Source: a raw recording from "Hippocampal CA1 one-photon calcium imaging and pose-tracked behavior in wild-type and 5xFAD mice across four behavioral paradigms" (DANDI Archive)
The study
A collection of miniscope recordings from dorsal hippocampal CA1 of freely moving mice in open fields and a fear task, made for asking how CA1 cells represent place, movement, objects and context across days, genotypes and treatments.

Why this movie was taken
It is one recording of many, not chosen for what it shows. A wild-type male, 7 months old, explores a round 98 cm arena with black, white and striped sectors, a week after a session on a striped floor. GCaMP6s brightens as calcium rises in active neurons. Left: fluorescence, fixed contrast. Right: local dF/F above each pixel's 30th percentile, diffuse background removed, black 0 to white +10.2%; field-wide changes show only on the left. Excerpt of 59.43 s from 410 s into the session; 178 frames, about 0.33 s each (10 raw frames averaged), motion-corrected; 2.53 µm per pixel. Lossy compression leaves blocky texture. The mouse itself is not shown. Scored rearing: 3.3-3.8, 14.4-15.0, 24.9-25.5, 42.0-43.1, 47.1-48.1, 52.2-53.2 s; by the wall: 27.4-28.1, 36.7-40.2, 42.9-49.3, 51.5-54.0 s. Speed (2 s means): 2-18 cm/s.

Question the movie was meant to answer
Which spots in the field change brightness, when, and do changes coincide with the mouse's position, speed or rearing?

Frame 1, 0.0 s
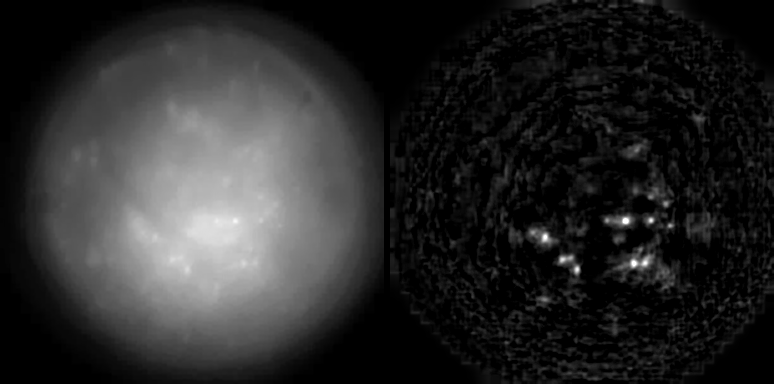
The system is dorsal hippocampal CA1, where densely packed pyramidal cells receive input from CA3 and entorhinal cortex while local interneurons keep most of them quiet. When a cell fires, especially in a burst, calcium enters through voltage-gated channels and GCaMP6s brightens, then fades over a second or more, so each spot reports recent spiking rather than single spikes. In other work, many CA1 cells fire in particular places, and speed and behaviours such as rearing can modulate them. Here the question is which cells become active as a wild-type mouse explores a patterned arena, and whether their timing follows position, speed or rearing.

At this moment activity is sparse: roughly ten compact, about soma-sized sources stand above their own baselines, in a few loose groups, while most of the field stays near baseline. They are probably pyramidal cell bodies, though the label alone does not exclude interneurons. Fainter haze around the paired cells may be neuropil or out-of-focus neighbours, and the broad raw glow mixes these with resting fluorescence and uneven illumination. No rearing or wall contact is scored yet. One frame cannot tell whether these cells are starting to fire or still clearing calcium from earlier bursts.

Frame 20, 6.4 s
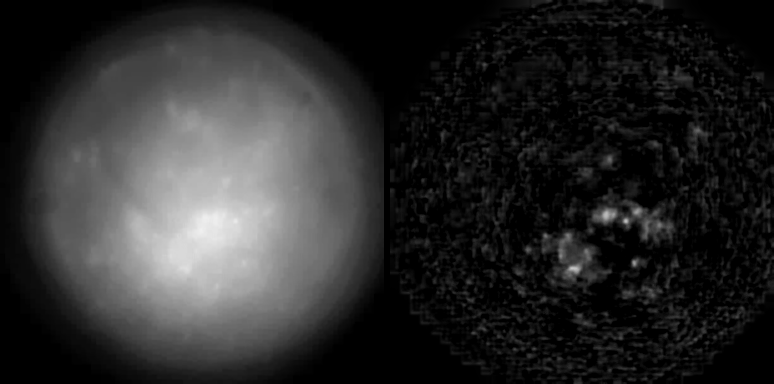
The active ensemble is turning over: different CA1 cells take turns, without a synchronous burst of cells. The neighbouring pair among the first active cells stays bright through about 2 s, then fades to a faint remnant, so those cells were probably still firing at the start and then let calcium clear. A source between the two main groups switches on by 1.0 s and fades over the next few seconds, while a cell in the central row rises to its brightest near 3.4 s. One cell in that row stays detectable throughout, which suggests repeated firing.

By 6.4 s, a haze several soma widths across has replaced the sharp spots of one group, with one brighter edge. It is probably neuropil or out-of-focus cells active together; a small focus shift could also soften the spots. The rear at 3.3–3.8 s brings no obvious response shared by the cells. The raw glow of the whole field does climb, by 6–12% between 1.7 and 5.0 s, as the mouse speeds up from about 3 to 16 cm/s. It begins before the rear and is at least as large at the rim as in the centre, so it is probably a movement-linked optical, blood-volume or shared background change rather than these cells. Turnover was already under way, as place-tuned cells could produce.

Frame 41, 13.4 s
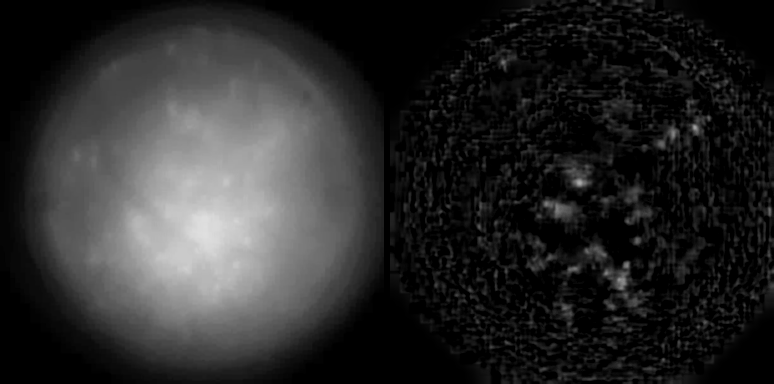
CA1 activity keeps passing from one small group of cells to another, and this happens with no rearing or wall contact scored, so neither is needed to drive the turnover. The central row dims to faint remnants by 8.7 s, as expected if those cells stopped firing and cleared calcium. The hazy patch lasts longer, with a sharp source on its edge and two more compact sources appearing beside it at 8.7 s. Those sharp sources make defocus a weaker explanation than local neuropil or deeper cells active together.

Activity is sparsest around 10.1 s, when an elongated source, perhaps two touching cells, rises beyond the haze. By 11.1 s several scattered cells are active, one of them compact and bright but already fading at 12.1 s. At 13.4 s two other groups and a few peripheral cells stand out. The raw glow dims by about 7–8% between 8 and 12.8 s, but equally at the centre and the rim, so it reports a change across the whole field and not quieter neuropil around these cells. Place or speed tuning could produce the sequence of cells, and this stretch cannot separate them.

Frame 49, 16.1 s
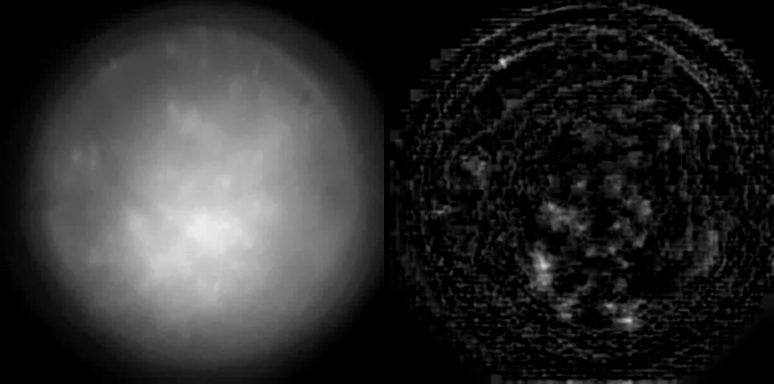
CA1 hands activity to other cells around the rear at 14.4–15.0 s, but the mixed timing argues against one shared rearing response. One central cell is brightest near 13.8–14.1 s and dims through the rear to a faint remnant, as if its burst ended beforehand and calcium then cleared. Its elongated neighbour, probably two or more touching cells, stays active through the rear and fades later. A compact cell farther from these switches on by 14.4 s and is still visible at 15.8 s.

A hazy group at the edge of the active region strengthens from about 15.1 s and is brightest at 16.1 s, when another source near it has also appeared. These later cells could reflect a new position, movement after rearing, or the rear itself; one event cannot separate them. The raw glow of the whole field rises 8–9% between 13.1 and 15.1 s, beginning before the rear and as strong at the rim as at the centre. That points to a shared optical or background change around the rear, and the rim arcs that strengthen with it, including the sharp spot there, are doubtful as neurons.

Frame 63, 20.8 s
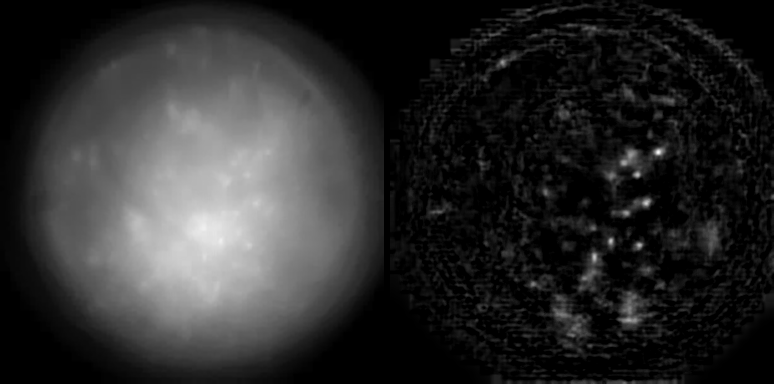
CA1 recruits a new ensemble over about three seconds, with no rearing or wall contact scored, so this rise needs neither. The hazy groups active after the last rear fade between about 17 and 20 s, as their cells or neuropil presumably fall quiet and clear calcium. One compact central cell is bright by 17.8 s, stays so until about 19 s, then dims by 20.8 s while its immediate neighbour brightens. Two more cells are clear by 19.1 s, others join by 20.1 s, and a further cluster brightens by 20.8 s.

Several of these cells also stand out in the raw fluorescence, which supports real calcium rises. Their staggered onsets argue against a single synchronous burst or a focus shift alone. Place-tuned cells with overlapping fields could fire in this order as the mouse moves, but a speed change could also recruit them. The two hazy patches near the field edge outlast this turnover, probably out-of-focus cells or neuropil.

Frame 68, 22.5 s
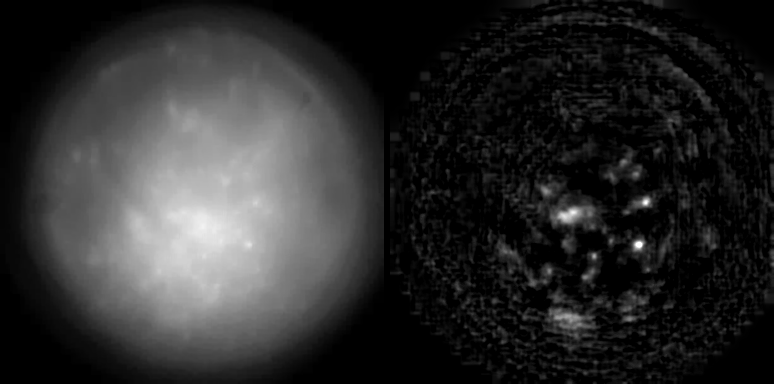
Individual CA1 cells now burst one after another while the group recruited just before falls quiet, again with no rearing or wall contact scored. The cell at the end of the central pair is brightest around 21.5–21.8 s and then begins to dim. A second compact cell, which had belonged to the previous group and dimmed by 21.2 s, brightens sharply again by 22.2 s and also stands out in the raw fluorescence. That step within about a frame or two suggests a new spike burst, and the slower loss of signal in the earlier cluster fits calcium clearance.

A broader source across the active region begins faintly near 22.2 s and is strong by 22.5 s. Its bright core inside a halo suggests one or more slightly deeper somata with nearby neuropil. The two hazy patches near the edge now diverge, one strengthening before easing and the other fading, so they are probably separate sources. Fine rim streaks suggest slight residual motion, but these opposite, local changes are hard to explain that way. The mouse entered the striped sector at 21.5 s, less than a second before these bursts, but the same sources were much dimmer during its earlier, shorter stays there. The floor pattern alone therefore does not explain them; a particular place within it, or slow speed (about 6 cm/s), could.

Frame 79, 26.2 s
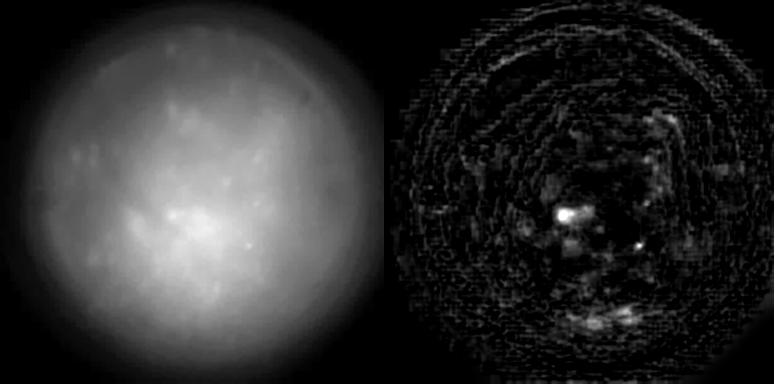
CA1 activity narrows onto a few neighbouring cells, and their burst builds before the rear at 24.9–25.5 s, so the rear cannot have started it. The broad source that appeared near 22.2 s resolves into at least two adjoining bright cores by 23.8 s. This refines the earlier reading of it as one core in a halo: probably two or more touching somata plus neuropil. A smaller cell beside them joins at 23.8 s and is nearly gone by 26.2 s. The larger core is still strong then while its partner has dimmed, so they are separate cells, and the larger one probably kept firing longer.

The compact cell that burst at 22.2 s loses only about 40% of its signal in three seconds. GCaMP6s clearance alone should remove more than that, so this cell probably keeps adding spikes. Near the field edge, the old hazy patch gives way to two tighter sources. Place tuning or approach to the rearing site could explain the early rise. The raw glow of the whole field also climbs from 23.8 s, before the rear and more at the rim than the centre, a shared change that these local cores do not follow. The rim arcs at 26.2 s go with it, so the curved streak among the outer cells is doubtful as activity.

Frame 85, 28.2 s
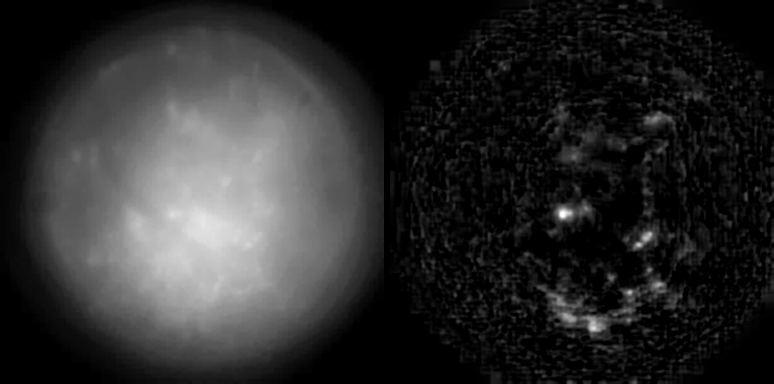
CA1 shifts activity from the sustained central burst toward cells nearer the field edge, just before and during the wall contact at 27.4–28.1 s. The larger central core stays bright through about 27.5 s, then eases, and its partner fades to a remnant. The larger cell probably kept firing longer, and both now seem to be clearing calcium.

A second source appears beside a small, persistently active cell by 27.2 s and is the stronger of the two by 28.2 s. Because only one of these close neighbours strengthens, a local burst is likely. Near the edge, the two tighter sources give way to an arc of patches, with one compact spot brightest around 27.5 s.

These changes begin slightly before the scored contact, so touching the wall need not trigger them; approach or place tuning could. The rim arcs also collapse near 27.2 s, however, so tissue or focus shift may contribute to the edge arc and the faint linear chain above the pair.

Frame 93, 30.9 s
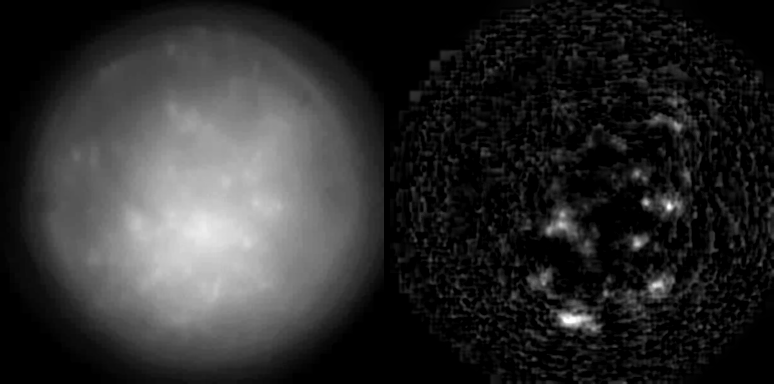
CA1 passes activity from the fading central burst to its neighbours, then recruits a new scattered ensemble about 2.5 s after the wall contact ended, with no rearing scored. The large central core dims from about 29.2 s as the tissue just beside it brightens into a broader cluster. Its former partner lies on another side, so this is probably a different neighbour firing, with neuropil adding the haze. Of the close pair, the more recently active cell fades while the persistent one stays visible and strengthens again by 30.9 s, suggesting renewed spikes.

Near the field edge, one patch of the arc becomes a strong source by 29.2 s and persists, so at least part of that arc was probably neural.

Two separate cells appear by 30.6 s; one is stronger at 30.9 s, when another joins beside it. Some of these also stand out in the raw fluorescence and outlast a brief rim disturbance at 30.6 s, favouring calcium rises, although the raw glow also shifts, so a focus contribution remains possible. Leaving the wall for new place fields could recruit them, as could speed.

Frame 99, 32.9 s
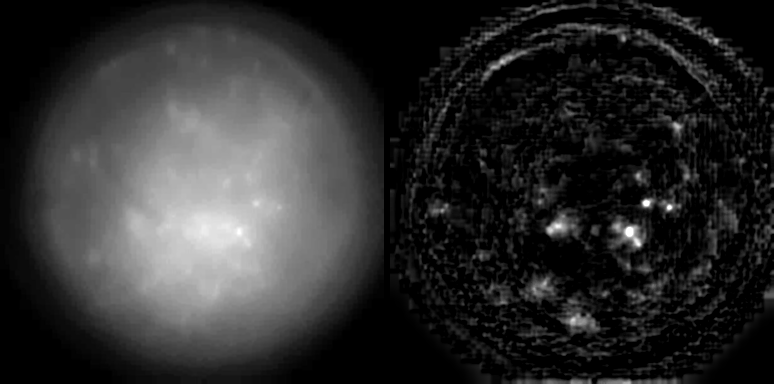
CA1 concentrates its activity in two close pairs of cells, with no rearing or wall contact scored. Beside an already active central cell, a neighbour appears by 31.6 s, overtakes it by 32.2 s and keeps brightening to 32.9 s, when it also stands out in the raw fluorescence. A climb lasting over a second suggests repeated spikes, with calcium building up faster than it clears. In the other pair, the cell that joined at 30.9 s strengthens and overtakes its partner by 32.6 s, while the partner eases after about 31.9 s.

Meanwhile the strong edge source fades steadily, and another outer source spreads into a dim band, probably as their cells quiet. The haze around the upper pair also thins, and the rim arcs strengthen from 31.6 s, so a focus shift may sharpen some spots and blur others. It cannot easily explain why adjacent cells swap rank, which favours separate bursts. Overlapping place fields or a speed change could produce the handover.

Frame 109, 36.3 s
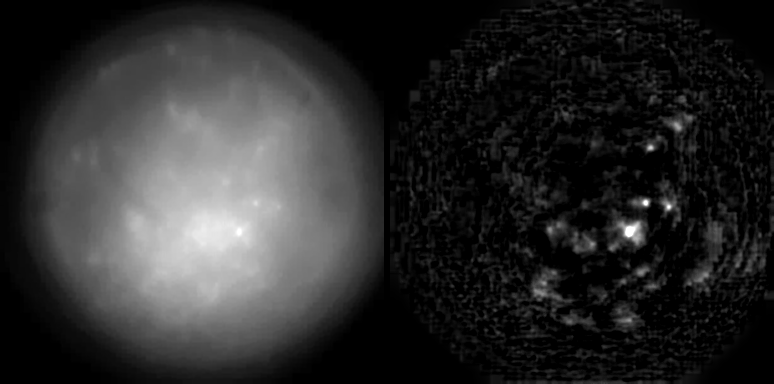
CA1 keeps two close groups of cells active while their surroundings turn over, with no rearing or wall contact scored. The dominant central cell stays bright for the whole interval, now more than four seconds after it appeared. That is long for calcium clearance alone, so it is probably still firing repeatedly. Its fainter partner fades from about 34.6 s, and by 36.3 s the bright core broadens on another side, as if a different touching cell had joined.

Both cells of the other pair persist, the stronger one easing by 36.3 s, while a small cell near them fades by 35.3 s. Toward the field edge, one source strengthens until about 35.6 s and another peaks near 34.6 s, so they are probably independent. The rim arcs weaken while the central core stays sharp, so a focus shift is unlikely to explain its persistence.

A compact cell is newly clear at 36.3 s, just before the wall contact scored from 36.7 s; approach or place tuning could recruit it.

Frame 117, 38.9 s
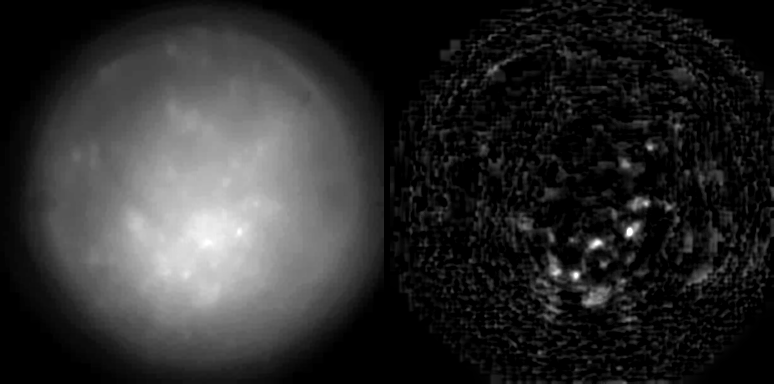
CA1 recruits a staggered chain of cells during the wall contact that began at 36.7 s, while the ensemble from before it recedes. A hazy patch beside the dominant central cell sharpens into a compact source by 37.3 s and persists, probably as one soma starts bursting within active neuropil. A group nearer the field edge peaks around 37.6–37.9 s and then fades, as a separate cell next to it appears by 38.6 s and strengthens. A broad, blurred source builds over about a second from 37.6 s, probably deeper cells or neuropil.

The central cell stays active but loses its surrounding haze, so its neighbours have probably quieted. The two newest compact cells also stand out in the raw fluorescence and outlast the rim arcs of 37.6–37.9 s, favouring calcium rises over tissue shift. Their spread-out onsets fit changing position along the wall better than one contact response. The cell that appeared just before contact dims until about 38.3 s and has recovered by 38.9 s, probably with renewed spikes, so it neither starts with contact nor falls silent because of it.

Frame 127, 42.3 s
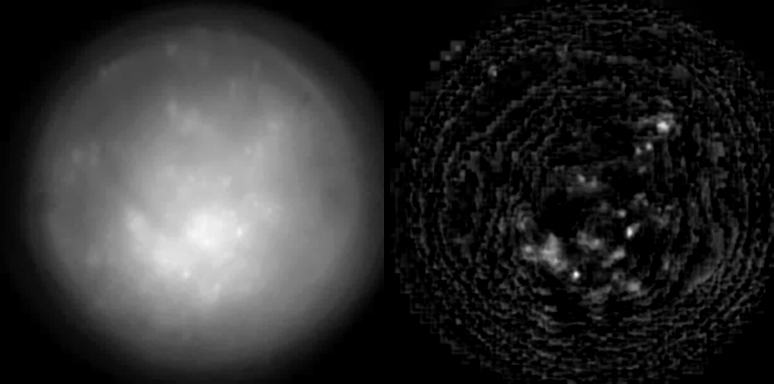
CA1 shifts from compact single-cell bursts late in the wall contact to a broad local surge about a second after contact ends at 40.2 s. A new cell among the central sources is clear at 39.6 s and then fades. The compact cell nearer the field edge is strongest around 39.6–40.3 s and declines slowly, probably clearing calcium with some further spikes. The cell that came on just before contact climbs through the end of it to a peak near 41.0 s, and a small cell joins it by 40.6 s.

From 41.0 s a patch several soma widths across flares beside the compact cell, peaks near 41.6 s and is dimming by 42.3 s. The neighbouring cell stays sharp throughout and the raw fluorescence brightens there relative to its surroundings, favouring neuropil or deeper cells active together over defocus alone. A weaker haze elsewhere follows similar timing, so shared input is possible.

The surge precedes the rear at 42.0–43.1 s, so rearing did not start it. It falls within the mouse's stay in one black sector (40.4–42.7 s), but the same tissue was dim during earlier stays there; leaving the wall, preparation to rear or rising speed might drive it. The glow of the whole field also climbs from about 40 s, from centre to rim alike, which is a separate, shared change. One source farther out is newly bright at 42.3 s, early in the rear, but the stronger rim texture makes a tissue shift possible.

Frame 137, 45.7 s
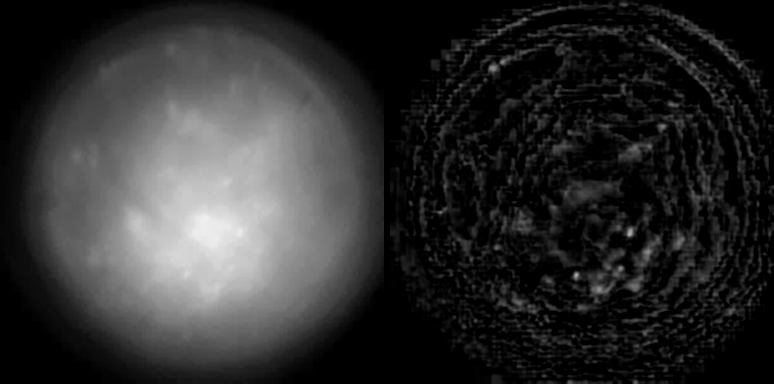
CA1 lets the surge from before the rear die away and passes activity to small neighbouring groups as the rear ends and wall contact begins at 42.9 s. The broad patch is already fading during the rear and largely gone by 44.7 s, as expected if its cells or neuropil stopped firing and cleared calcium. The outer source declines over about two seconds while the small sources next to it strengthen by 43.0–43.3 s and last to about 45 s. That local handover supports real activity in the outer source and weakens the tissue-shift explanation.

The persistent central cell gains a close partner by 43.0 s, which fades sooner than it does. A cluster nearer the field edge is recruited by 44.0–44.7 s, then softens. By 45.7 s most sources are weaker although wall contact continues, so contact alone does not sustain this ensemble. The mouse slows over these seconds from about 18 to 9 cm/s, so slowing or a changed position could explain the decline. The image is noticeably soft only around 44.0–44.3 s and the sources stay weak after it sharpens, so defocus probably explains little of it.

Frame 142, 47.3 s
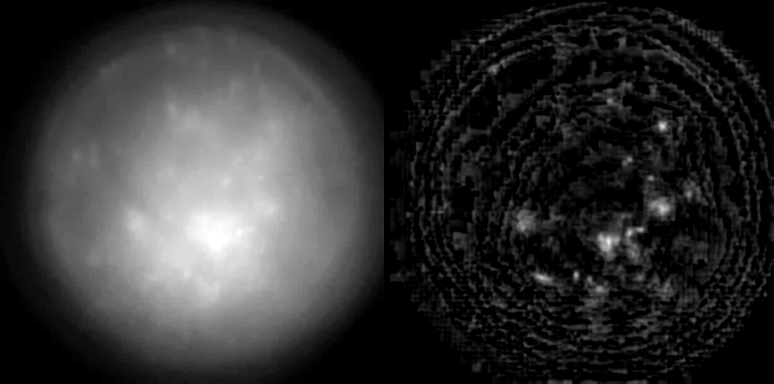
CA1 rebuilds an ensemble while wall contact continues, in two steps: a few cells about a second before the rear scored at 47.1–48.1 s, then a sharper jump at its start. The compact outer cell that was active around 42.3–43.3 s fires again, climbing from 45.7 to 46.3 s and staying visible to 47.3 s. The persistent central cell gains a close partner and a hazy neighbour by 46.3 s. That haze thins by 47.0 s, while an elongated source nearer the field edge strengthens steadily.

Between 47.0 and 47.3 s, two broader sources with bright cores appear on opposite sides of the central pair, probably somata with active neuropil. They stand out from their surroundings, which favours a real calcium rise. The raw glow brightens at the same time by the same fraction from centre to rim, so it does not add support: it is a shared optical, blood-volume or background change around the rear. Simultaneous onsets and changing rim texture leave some focus shift from the rear possible. Rearing-related input could drive this second step, but earlier rears showed no consistent response in the same cells, and position along the wall remains an alternative.

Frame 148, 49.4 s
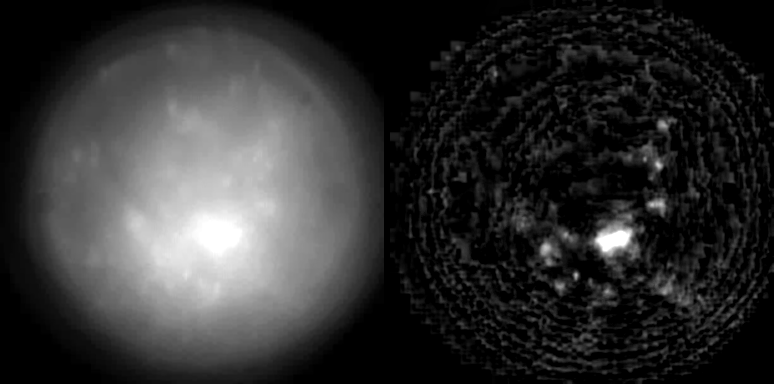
CA1 concentrates its activity in one strong local burst that starts near the rear's onset and keeps building about a second after the rear ends at 48.1 s. One of the two broad sources that lit up beside the central pair extends toward that pair by 48.0 s and becomes a single elongated core by 48.3 s. Two or more touching cells are probably firing repeatedly, with neuropil around them. The pair can no longer be told apart from this core, and its true peak is hidden because both the dF/F and the raw display reach their ceiling there.

The other source tightens by 48.0 s and then eases, while the tissue between it and the compact cell beyond it joins in, strongest near 48.3 s. Nearer the field edge, the elongated source spreads into a hazy cluster that mostly fades by 49.0 s, and a compact neighbour strengthens by 49.4 s.

The glow of the whole field drops 4–5% between 48.0 and 48.4 s while the core keeps growing. This, with the diverging time courses, weakens a focus or brightness shift as the explanation. The rear may have helped start the burst, but place along the wall could sustain it.

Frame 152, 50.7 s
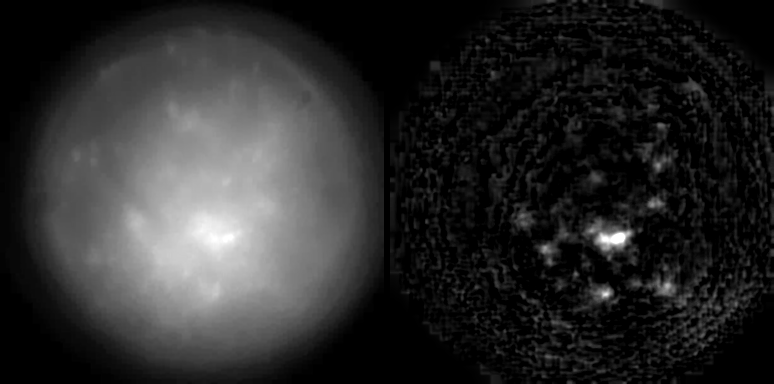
CA1 begins to let its strong local burst subside just after the wall contact ends at 49.3 s, with no rear scored. The elongated core shrinks steadily and by 50.7 s separates into a bright end and a dimmer one about 30 µm apart, which supports the reading of at least two touching cells. The dimmer cell has probably stopped firing sooner, while its partner may still be adding spikes.

The raw glow also falls, by 11–13% between 49.4 and 51.0 s, but by nearly the same fraction from the centre to the rim. It therefore reports something shared by the whole field rather than calcium clearing around the core. It coincides with the mouse slowing from about 11 to 2 cm/s. Because the core is at the display ceiling, part of its apparent shrinkage may come from this overall dimming.

Activity does not fall everywhere: nearer the field edge, one cell climbs from a faint spot at 49.4 s to a compact source by 50.4 s, as two small neighbours fade. The compact cell beyond the core and the chain of small cells on its other side also dim. A shared brightness change would not easily produce these opposite local changes. Leaving a place field along the wall, or stopping, could explain the decline.

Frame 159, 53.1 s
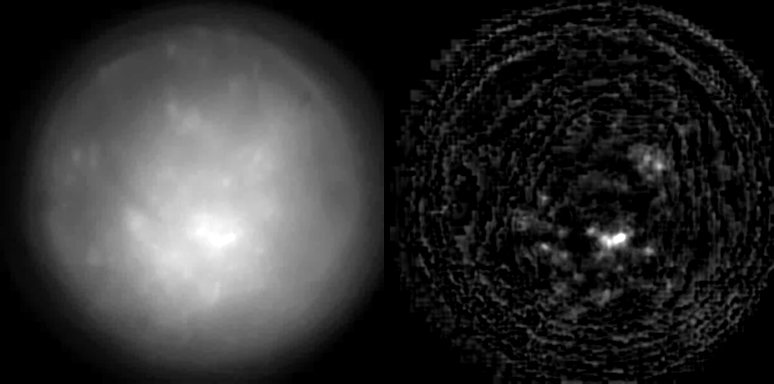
CA1 keeps the core of the strong burst active while most of its companions fall quiet, then begins recruiting a different local group during the rear at 52.2–53.2 s. A compact cell separates from the core's haze by 51.0 s, before wall contact at 51.5 s, peaks around 51.4–51.7 s and fades by 53.1 s, so contact did not start it. The core's brighter end outlasts it, which suggests renewed spikes rather than calcium clearance alone. The cells nearer the field edge fade in turn, some before the rear.

By 52.4 s a hazy patch appears across the active region and strengthens to 53.1 s, with compact spots inside it, probably somata within active neuropil. The raw glow also brightens by about 11–12% everywhere from centre to rim, but this begins at 51.4–51.7 s, before the rear, and has levelled off by 52.4 s. Such an even change is more likely a shared optical, blood-volume or background shift around approach and rearing than local neuropil, and it may explain the transient central band. The patch keeps growing locally after the glow has levelled off, so it is more likely neural; place along the wall remains an alternative.

